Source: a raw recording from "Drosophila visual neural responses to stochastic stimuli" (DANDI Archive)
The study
The authors change ion channel expression in single cell types of the fly's motion-detection circuit, image neurons by two-photon microscopy while flies view visual stimuli, and ask how input timing relates to the speed tuning of motion detection. T4 cells respond to moving light edges, T5 to dark edges.

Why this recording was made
It is one of many, from a living female Drosophila. Its label indicates a genetic control: a cacophony (calcium channel) RNAi transgene with no target cell type. T4 and T5 express GCaMP6f, which brightens as calcium rises. Left: fluorescence. Right: change from each pixel's 25th percentile in this clip (dF/F, -42.6% black to +581.5% white). The clip covers 0 to 59.69 s of a longer session, 4 raw frames averaged per frame (about 0.31 s), assuming 13 Hz; the series header says 3 Hz, taken as an error. Scale is not recorded. The session included isolated bars, but what was shown during this clip, and when, is not stored. Averaging and smoothing blur fast events. Stored frames appear already motion-corrected, so black margins and jumps can occur, and shifting edges can mimic signal; stripes or uniform flicker are probably stray stimulus light. Bleaching is uncorrected.

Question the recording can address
Does T4/T5 fluorescence change during this minute in a control fly, and if so where and when?

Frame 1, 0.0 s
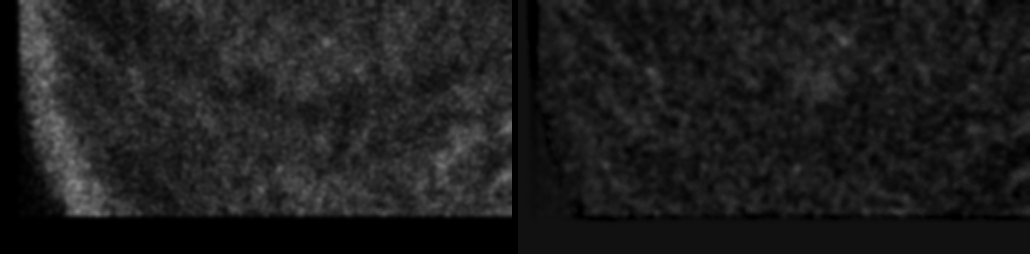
T4 and T5 neurons in this living fly appear to be at or near resting calcium as the clip opens: the dF/F half is uniformly low and grainy, with only faint patches that noise could explain. Their dim GCaMP6f fluorescence fills most of the tissue, with a brighter curved band along one margin and small brighter arcs at the opposite side. The band may be a dense layer of labelled processes or the tissue edge, and the arcs may be neurites or cell bodies, but one frame cannot settle this.

From other work, T4 dendrites in the medulla and T5 dendrites in the lobula collect inputs that see neighbouring points with different delays. Each cell combines them so that one direction of motion excites it most, and its axon ends in one of four direction-specific lobula plate layers. Excitation admits calcium, which GCaMP6f reports with a lag.

Cacophony forms the pore of the main presynaptic calcium channel, so knocking it down in an input neuron should alter transmitter release and perhaps its timing. Here the RNAi has no target cell type, so the circuit should be essentially normal. The minute tests whether, where and when these cells respond, although the stimulus timing is unknown.

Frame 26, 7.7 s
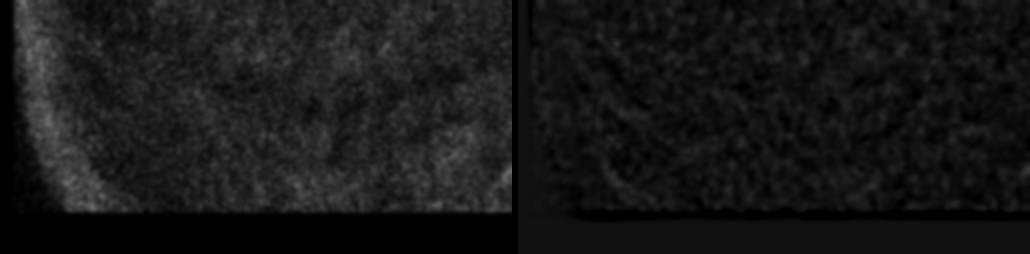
T4 and T5 show no clear calcium response during these eight seconds. Their GCaMP6f signal stays low and grainy across the neuropil, with no patch or layer that brightens and then decays as a driven group of neurites should. Three other control flies recorded the same way are also quiet from about 4 to 8 s, so probably no effective moving edge has been shown yet.

The faint central patch in the opening dF/F frame is gone by 1.2 s. Neuropil fluorescence then falls by about a sixth, mostly in the first four seconds, and levels off. Calcium falling after earlier activity, perhaps a response to the start of scanning, could explain this. Steady bleaching fits the levelling off less well, and a small change in focal depth remains possible. The curved marginal band persists throughout, so it is a stable labelled structure or tissue border, not a passing response. The thin dF/F line along its inner side comes and goes as the tissue edge shifts, so it is probably residual brain movement rather than calcium entry.

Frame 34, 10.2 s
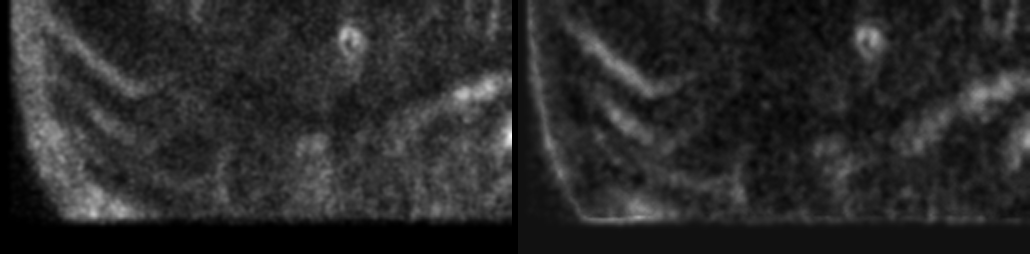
T4 or T5 neurites have probably begun to take up calcium, the first response of the clip. From 8.9 s, a bright patch and a thin process appear on the side opposite the curved band. An oblique band joins them by 9.2 s and extends inward. Slender processes beside the curved band brighten steadily from 9.2 s, and a small ring lights abruptly at 10.2 s, when the early thin process has faded.

The longest slender process was already faintly visible at rest, and its fluorescence rises nearly threefold by 10.2 s along almost the same line. Calcium entry into a neurite already in view explains that better than new anatomy arriving from another depth. Other control flies recorded the same way also brighten between about 8 and 10 s, which points to a shared stimulus schedule rather than one fly's movement.

The tissue border does shift outward slightly and gains a dF/F rim, so some brain movement accompanies the onset. The ring could be a cell body with its nucleus excluding GCaMP6f, or a process cut across.

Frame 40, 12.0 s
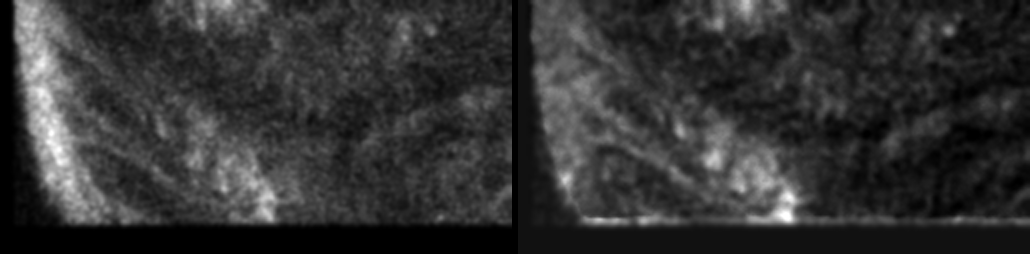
T4 and T5 neurites are now probably taking up calcium in sequence, as if a stimulus were passing across neighbouring receptive fields. The ring peaks near 10.5 to 10.8 s, then fades where it sits, while the oblique band also dims. Near the inner ends of the slender processes, a compact spot lights by 11.4 s. A brighter one appears farther from the marginal band at 11.7 s, and by 12.0 s both are dimmer and a mottled patch beyond them is active. The optic lobe is retinotopic, so a moving edge should recruit adjacent columns in order.

The marginal band takes part too. At 11.7 s its end away from the base jumps to about two and a half times resting brightness, and by 12.0 s the peak has moved along it toward the base while the first end dims. Its outer edge shifts only slightly, so a calcium front travelling along labelled neurites fits better than brain movement. The band may be a dendrite layer, T4's in the medulla or T5's in the lobula, with the slender processes as fibres leading from it toward terminals, but this plane cannot tell which.

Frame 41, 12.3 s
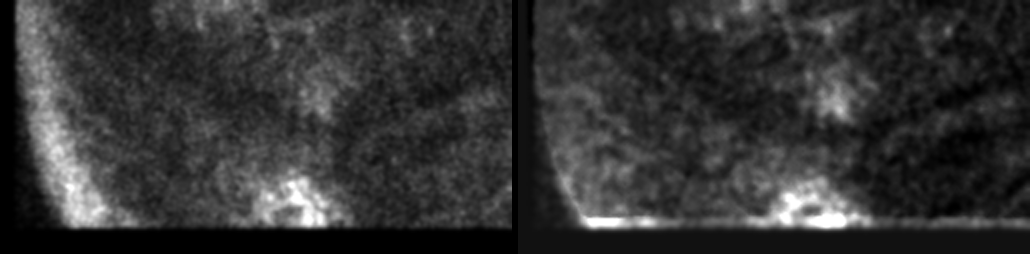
T4 or T5 neurites are probably still being recruited in order, with the active zone now farther from the marginal band. In about 0.3 s the slender processes almost vanish and the mottled patch fades. A brighter, lobed cluster around a dark gap appears at the next position, along with a separate diffuse patch deeper in the neuropil. A group that dims by half within 0.3 to 0.6 s as the next one peaks is what GCaMP6f would show when calcium entry is brief and passes from column to column.

The marginal band keeps step. Its brightest stretch has reached its base, while its far end has fallen most of the way back to rest. Two structures carrying a front at the same time, with little movement of the tissue edge, make a change of imaging plane an unlikely cause, although some tilt could alter the lobes' outlines.

The cluster is also bright in raw fluorescence, so it is real labelled tissue, although image-border shifts inflate its dF/F at the cut edge. Its gap may be space between terminals or an unlabelled profile.

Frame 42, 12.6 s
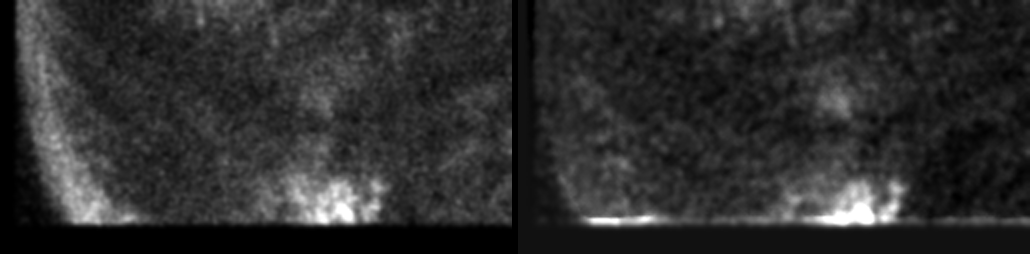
T4 or T5 neurites are probably taking up calcium in sequence, as expected if an edge is crossing neighbouring receptive fields. Within the cluster, the lobes nearer the marginal band dim sharply while their dark gap stays faintly visible in almost the same place. Meanwhile the adjacent lobes farther from the band brighten, and a thin process lights up beyond them. The deeper patch also dims where it sits.

A side that fades in place while its neighbour lights is hard to explain by a change of plane. The advance has kept the same direction since 11.4 s, and a fall this quick is plausible for GCaMP6f once calcium entry stops. Single columns are not resolved here, and it is unclear whether the lobes are dendrites or terminals.

The marginal band is dimming from its far end toward its base, which now stays brightest. That order matches the front's passage along it, so falling calcium explains the dimming better than tilt. The cluster's lowest strip lies at the shifting image border, so its dF/F is unreliable.

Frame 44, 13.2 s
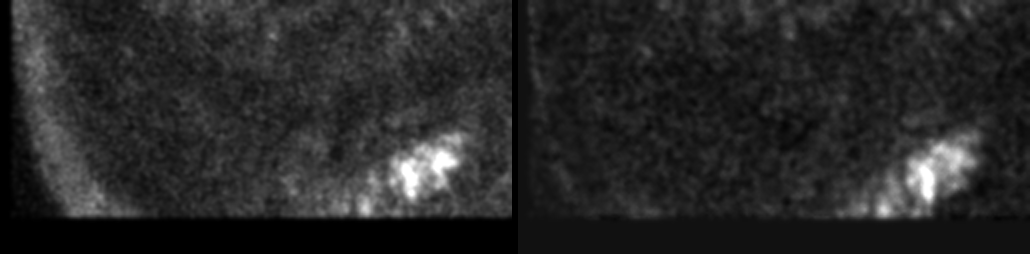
T4 or T5 neurites are probably still taking up calcium in sequence, and the active zone now runs obliquely inward, away from the marginal band. At 12.9 s the cluster's older, band-side lobes have faded to a diffuse glow. Compact bright spots and a curved process around a dark gap mark the next group. By 13.2 s the spots have dimmed, and a larger lobed group beyond them is strongest in both raw fluorescence and dF/F. The marginal band has by now almost returned to rest.

Tissue borders move far less than this front, so sideways brain motion cannot carry it. The front has also kept a nearly constant speed since 11.4 s, as a stimulus moving steadily across neighbouring receptive fields would produce. The new group lies mostly clear of the image border, making its dF/F more trustworthy. The changing lobe outlines still allow some tilt through the arbor, and whether these are dendrites or terminals is not clear.

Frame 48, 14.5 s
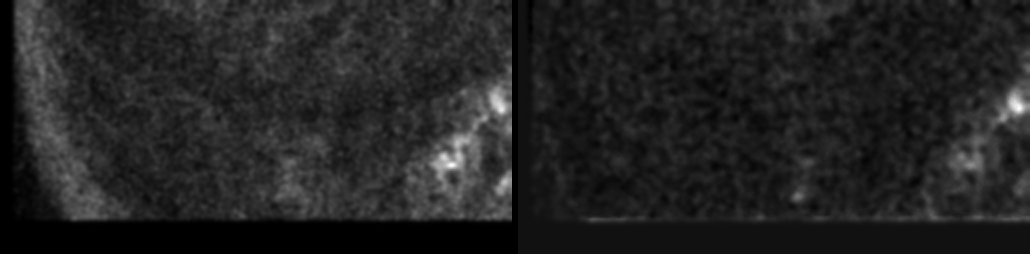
T4 or T5 neurites probably continue to take up calcium in sequence, with each active group clearing calcium as the next is recruited farther from the marginal band. At 13.5 s the group's band-side strip has dimmed while its far half reaches the strongest signal. That half then keeps nearly the same outline at 13.8 s as it dims, and most of its dF/F is gone by 14.5 s. A new spot meanwhile appears beyond it at 14.2 s and brightens by 14.5 s at the side edge of the view.

Fading within a preserved outline is the best evidence so far for calcium decay rather than a changing plane, and roughly a second suits GCaMP6f. The later changes in lobe shape and a thin dF/F line at the image border still point to slight movement.

The same inward order fits an edge crossing neighbouring receptive fields, but its direction and polarity, and whether T4 or T5 responds, remain unknown. Further recruitment may now lie outside the view.

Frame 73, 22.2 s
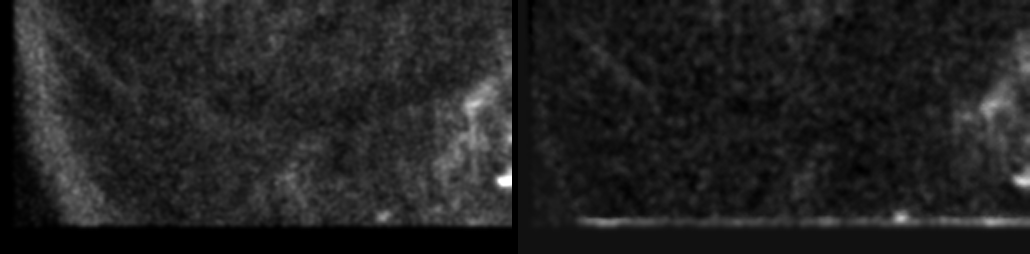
T4 or T5 neurites now brighten at scattered sites rather than along one advancing front, so an edge crossing neighbouring receptive fields does not explain this stretch well. The neuropil as a whole also stays roughly a quarter brighter than before the first bout. Two other control flies stay raised over the same seconds, so part of this is probably a sustained response to the stimulus. The side-edge spot dims slowly and is still visible at 18.5 s. That outlasts a typical GCaMP6f decay after a brief calcium pulse, suggesting sustained or repeated drive, or simply labelled tissue staying in plane.

By 18.5 s, slender processes and compact lobes light up nearer the marginal band. By 19.7 s a sharp hooked process brightens where the lobed group had faded, and most local signal is gone by 20.9 s. The other control flies show no matching burst then, so this is probably this fly's own activity or a change of plane rather than a stimulus response.

From 21.5 s a branched group and an intense spot brighten at the side edge and are strong by 22.2 s, about 12 s after the first onset. The image border shifts too, leaving a strong dF/F line, so movement may contribute.

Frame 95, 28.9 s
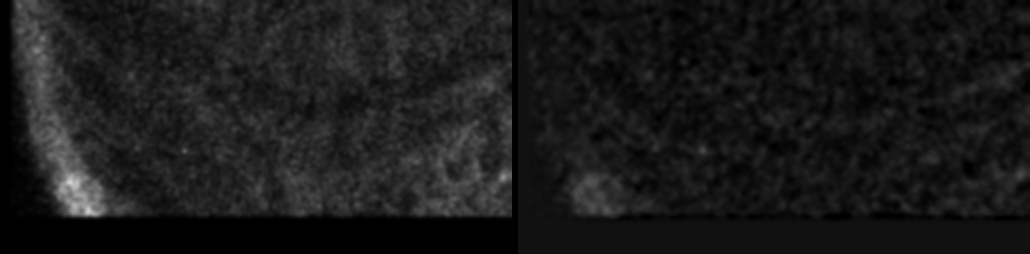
T4 or T5 neurites probably take up calcium in sequence again, the pattern expected if a second stimulus crosses neighbouring receptive fields. A short process beside the marginal band lights at 23.4 s, a field of tufts farther inward at 24.0 to 24.3 s, a cluster at mid-field at 24.6 s, and a dense lobed cluster toward the side edge at 25.5 s, each fading as the next peaks. The direction, track and speed match the first bout's later sequence. The marginal band stays near rest throughout, although it had more than doubled then. This stimulus therefore probably drives a different set of cells, perhaps through the opposite edge polarity, but that is a guess.

The branched group keeps a broadly similar place and shape from 22.2 to 24.3 s while the tufts appear, so a wholesale change of plane is unlikely. The cluster has largely dimmed by 26.8 s, and the neuropil is near its resting signal by 27.7 s.

By 28.9 s the marginal band's base has brightened gradually, while the image border and the tissue edge hardly move. Slow calcium entry there is plausible, although a small focal change is not excluded.

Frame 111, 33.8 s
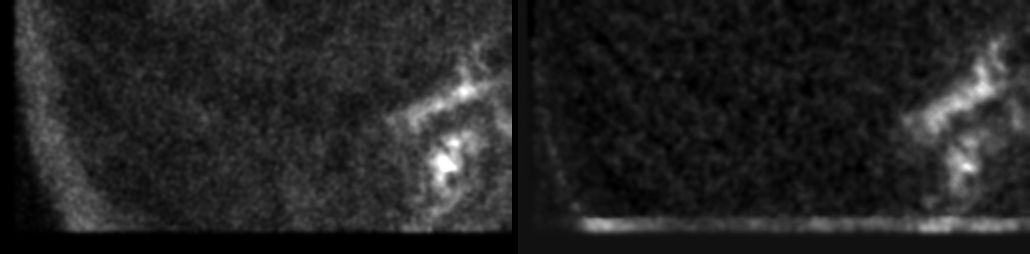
T4 or T5 neurites have probably started a third bout of calcium entry after about five quiet seconds in the neuropil. Fluorescence stays near rest until 32.9 s. At 33.2 s a process lights at the side edge, and by 33.8 s an oblique, side-branched process and a compact lobed cluster there are intense in both raw fluorescence and dF/F. The oblique process recalls the one at 9.2 s, and strong activity also restarted at this side near 22 s. The spacing of about 12 s, with other control flies brightening again at about 33 s too, points to a repeated stimulus.

The image border shifts as this bout starts, with only a trace of shift at 32.9 s, and the bright border strip is not calcium. Movement may contribute, but the resting anatomy after two bouts matches that before them nearly as well as it matches itself, once a slight sideways shift is allowed for. The imaging plane has therefore stayed almost the same.

The marginal band's base faded largely in place by 30.5 s while the border held steady, so a local calcium decay there is likely, though a small focal change remains possible.

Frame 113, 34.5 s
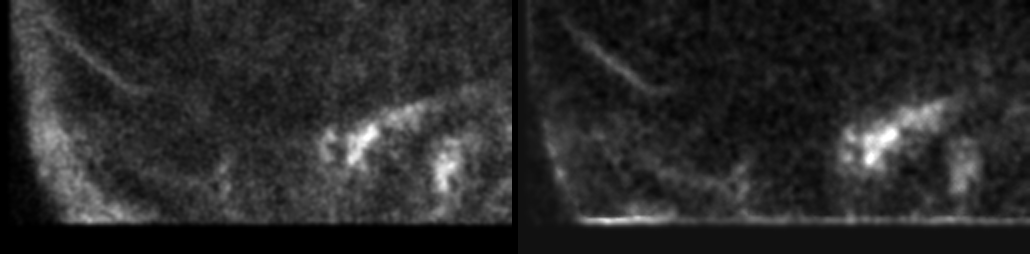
T4 or T5 neurites probably take up calcium in sequence again, but this time the activity runs toward the marginal band, opposite to the sequences of the first two bouts. At 34.2 s the oblique process's side branch has faded while lobes light at its band-facing end. By 34.5 s the strongest dF/F lies farther that way and the rear has dimmed. The compact cluster dims nearly in place, so sideways brain motion cannot carry the front.

This front also follows a different track. It lies clearly farther from the cut image border than the earlier fronts did at the same distance from the band. In other work, T4 and T5 cells preferring different directions end in different lobula plate layers (PMC6361130), so a reversed stimulus recruiting a separate layer would look like this. Layers are not marked here, so that remains an inference.

A slender process beside the marginal band also emerges, as at 9.8 s, after an oblique band had extended inward. The marginal band brightens toward its base at 34.5 s, with its outer edge almost still, so calcium entry there is likely.

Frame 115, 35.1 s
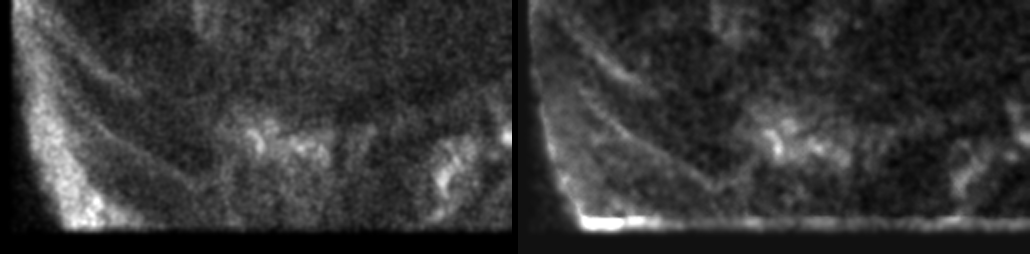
T4 or T5 neurites are probably still recruited in order toward the marginal band, while activity behind them subsides. The intense lobes of 34.5 s have mostly faded by 34.8 s, as a broader mottled group lights on their band-facing side. By 35.1 s a weaker group lies farther that way and the oblique process behind it is nearly lost. The image border barely moves during the first step, so in-plane brain motion does not explain it. Neighbouring receptive fields crossed in order would, and GCaMP6f can decay nearly this fast.

The marginal band is recruited at the same time, beginning at its base. The base reaches more than twice its resting brightness at 34.8 s, and by 35.1 s the bright stretch has spread along the band. In the first bout the band's front ended at the base, so its direction has reversed together with the neuropil's, which calcium explains better than tilt. A second slender process emerges beside the band and sharpens by 35.1 s.

The border shifts clearly by 35.1 s, so the thicker edge strip, and perhaps the new spot at the side edge, may be movement.

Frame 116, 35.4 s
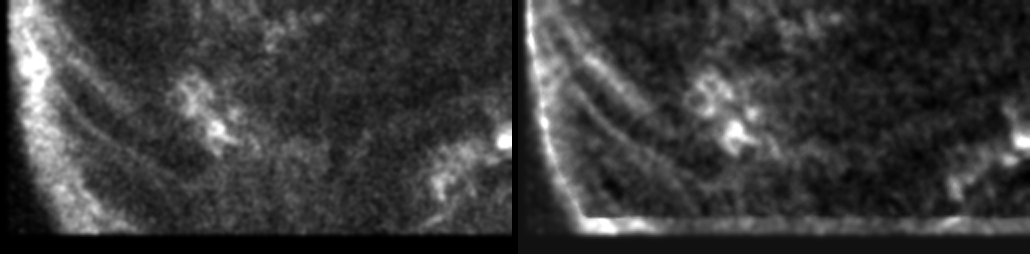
T4 or T5 neurites are probably still recruited in order toward the marginal band, with a sharper, stronger group now at the front. The mottled group of 35.1 s fades to a diffuse glow. Nearer the band, an intense forked lobe, a separate spot and a ring-like profile light up in both raw fluorescence and dF/F. The compact cluster near the side edge shifts only slightly, far less than the front advances, so sideways brain motion cannot carry it. Neighbouring receptive fields being crossed in order still fits, though the new outlines allow some change of plane.

The marginal band's peak has moved from its base to farther along it, at nearly three times resting brightness, while the base dims. A front that travels along the band in step with the neuropil, and in the reverse order to the first bout, is probably calcium in retinotopically arranged neurites. The brain does move slightly, since the band gains a thin outer dF/F rim and the image border shifts, so some of the rise at its edge is not calcium.

The side-edge spot persists and brightens along with a process leading to it, making calcium entry there plausible, although tissue drifting into view could contribute.

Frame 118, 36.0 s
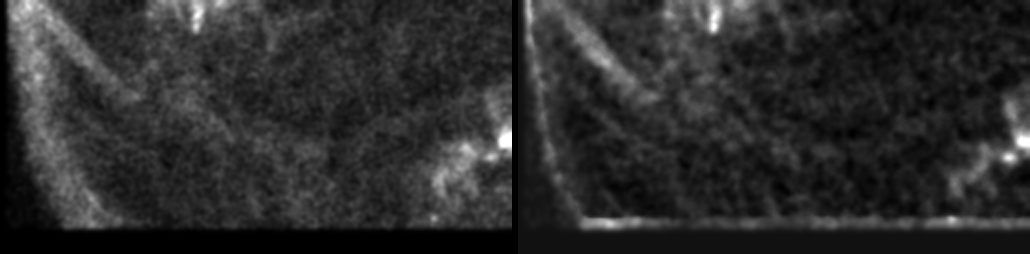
T4 or T5 neurites in the group nearest the marginal band are probably clearing calcium, while the next active site lies at the edge of the view. The forked lobe is nearly gone by 35.7 s. The ring-like group beside it leaves a mottled glow in about the same place, which fades by 36.0 s. The lobe loses half its signal in about 0.3 s, as other sites do in these bouts. GCaMP6f signals decay at about 1 to 5 per second at 20 °C (PMC5138832), a half-time of 0.14 to 0.7 s, so no change of plane is needed.

A short, intense process appears at the view's edge by 35.7 s and persists. It lies no closer to the marginal band than the fading ring-like group, so the front now seems to run alongside the band and probably continues out of view.

The band dims from its base onward while its far end is last to fade, completing the sweep along it. One slender process beside that end stays bright while its neighbour fades, as if the two were reached at different times. The side-edge spot and compact cluster persist, suggesting sustained drive or labelled tissue remaining in plane.

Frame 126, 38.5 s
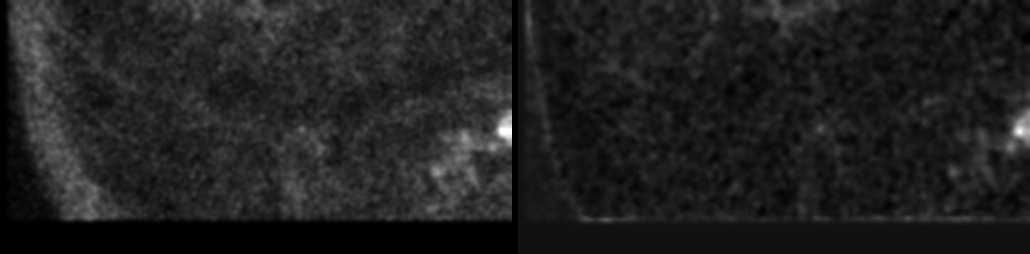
T4 or T5 neurites are mostly clearing calcium as the third bout ends, probably because the drive to the cells in view has stopped. The slender process beside the marginal band dims sharply along much the same line by 36.3 s and is lost by 36.9 s. The short process at the view's edge fades to a diffuse glow that keeps weakening. Decay over several hundred milliseconds is plausible for GCaMP6f, although a faint, differently placed streak beside the slender process at 36.3 to 36.9 s allows some tilt. No new front forms, so recruitment has stopped or left the view.

The compact cluster subsides more slowly, and the side-edge spot remains bright at 38.5 s, over three seconds after it appeared. It persists while the image border shifts back and the edge strip thins, so sideways drift alone is a weaker explanation. Sustained or repeated calcium entry is likelier, but a brightly labelled structure remaining in plane is not excluded.

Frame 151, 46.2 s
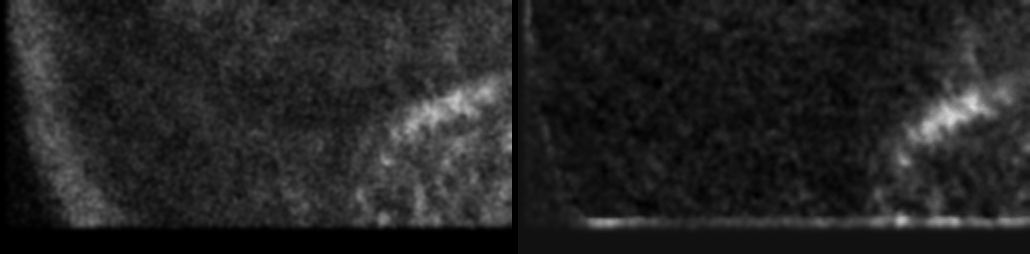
T4 or T5 neurites have probably begun a fourth bout of calcium entry near the side edge, about 12 s after the third. This spacing now recurs three times, and most of the other control flies brighten at nearly the same moment, so a repeated stimulus is the likeliest cause. Mottled tissue lights at the side edge at 45.5 s, an oblique band at 45.8 s, and by 46.2 s that band is serrated, intense and longer toward the marginal band. The front therefore already moves in the third bout's direction. It follows a line faintly visible at 39.7 s, and the image border hardly moves from 44.9 s, so calcium entry into neurites already in view is likelier than motion.

Between bouts the side-edge spot fades largely in place and is gone by 40.9 s, while the neuropil stays above rest, as it did after the first bout. The compact lobes seen at 18.5 s light again at nearly the same site around 41.5 to 42.5 s, so these are probably real neurites with recurring activity. The marginal band's base brightens, shows fine processes at 42.5 s and subsides by 44.9 s. The border shifts more than during its earlier rise near 28.9 s, so movement could contribute this time.

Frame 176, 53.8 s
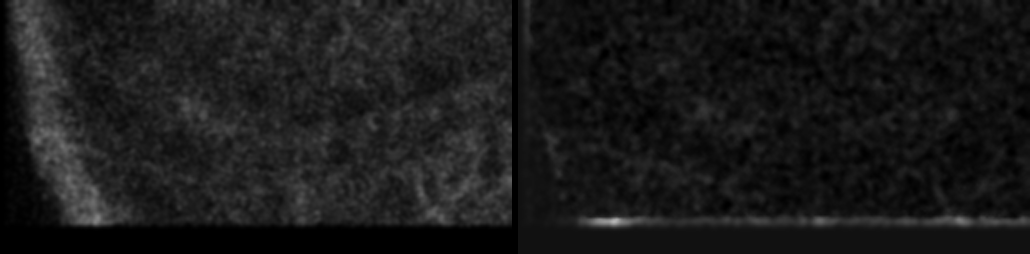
T4 or T5 neurites are probably recruited in order toward the marginal band again, then clear calcium as the fourth bout ends. The front advances in successive steps of 0.3 s: along the serrated band to its band-facing end by 46.5 s, to mid-field by 46.8 to 47.1 s, and to an intense lobed cluster much closer to the marginal band by 47.4 to 47.7 s. By 48.6 s that cluster is a diffuse glow and a slender process beside the band brightens; both have largely faded by 49.8 s.

The order and track match the third bout, so neighbouring receptive fields crossed by a repeated stimulus fit better than tilt, although the tissue jumps slightly sideways near 47.4 s. The marginal band stays at rest throughout. It was silent in the second bout too but more than doubled in the first and third, so alternate stimuli probably drive different cells, perhaps T4 and T5 in turn, although neither can be identified here.

Thin processes at the image border outlast this sequence. Two appear at 49.8 s and one is prominent at 51.4 s, dimming largely in place until nearly gone at 53.8 s. This may be sustained drive, but the changed arrangement suggests some movement. The remaining neuropil is near rest.

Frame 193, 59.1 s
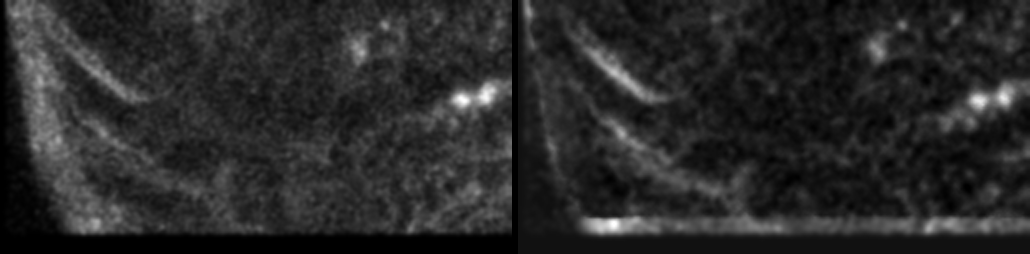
T4 or T5 neurites have probably begun a fifth bout of calcium entry, again near the side edge and about 12 s after the fourth. The neuropil stays near rest through 57.2 s, apart from a weak spot near the marginal band. A diffuse patch lights at the side edge from 57.8 s, joined by an oblique row of puncta at 58.2 s. By 59.1 s the patch has dimmed while two compact spots in the row become intense in both raw fluorescence and dF/F. Two slender processes beside the band are faint at 58.2 s and bright by 59.1 s, and a small spot lights near where the ring stood at 10.2 s.

This closely repeats the first bout's opening at 8.9 to 10.2 s, in the same places and order, and resembles it more than any other bout's opening. After four intervening intervals of about 12 s, the stimulus series may be starting over. That the same neurites return also argues against chance changes of plane.

No single moving front is visible yet, so separate arbors may be driven together, as in the first bout before its sequence began. The image border shifts by 57.2 s, before the brightening, and the band gains an outer dF/F rim at 59.1 s, so slight movement contributes.

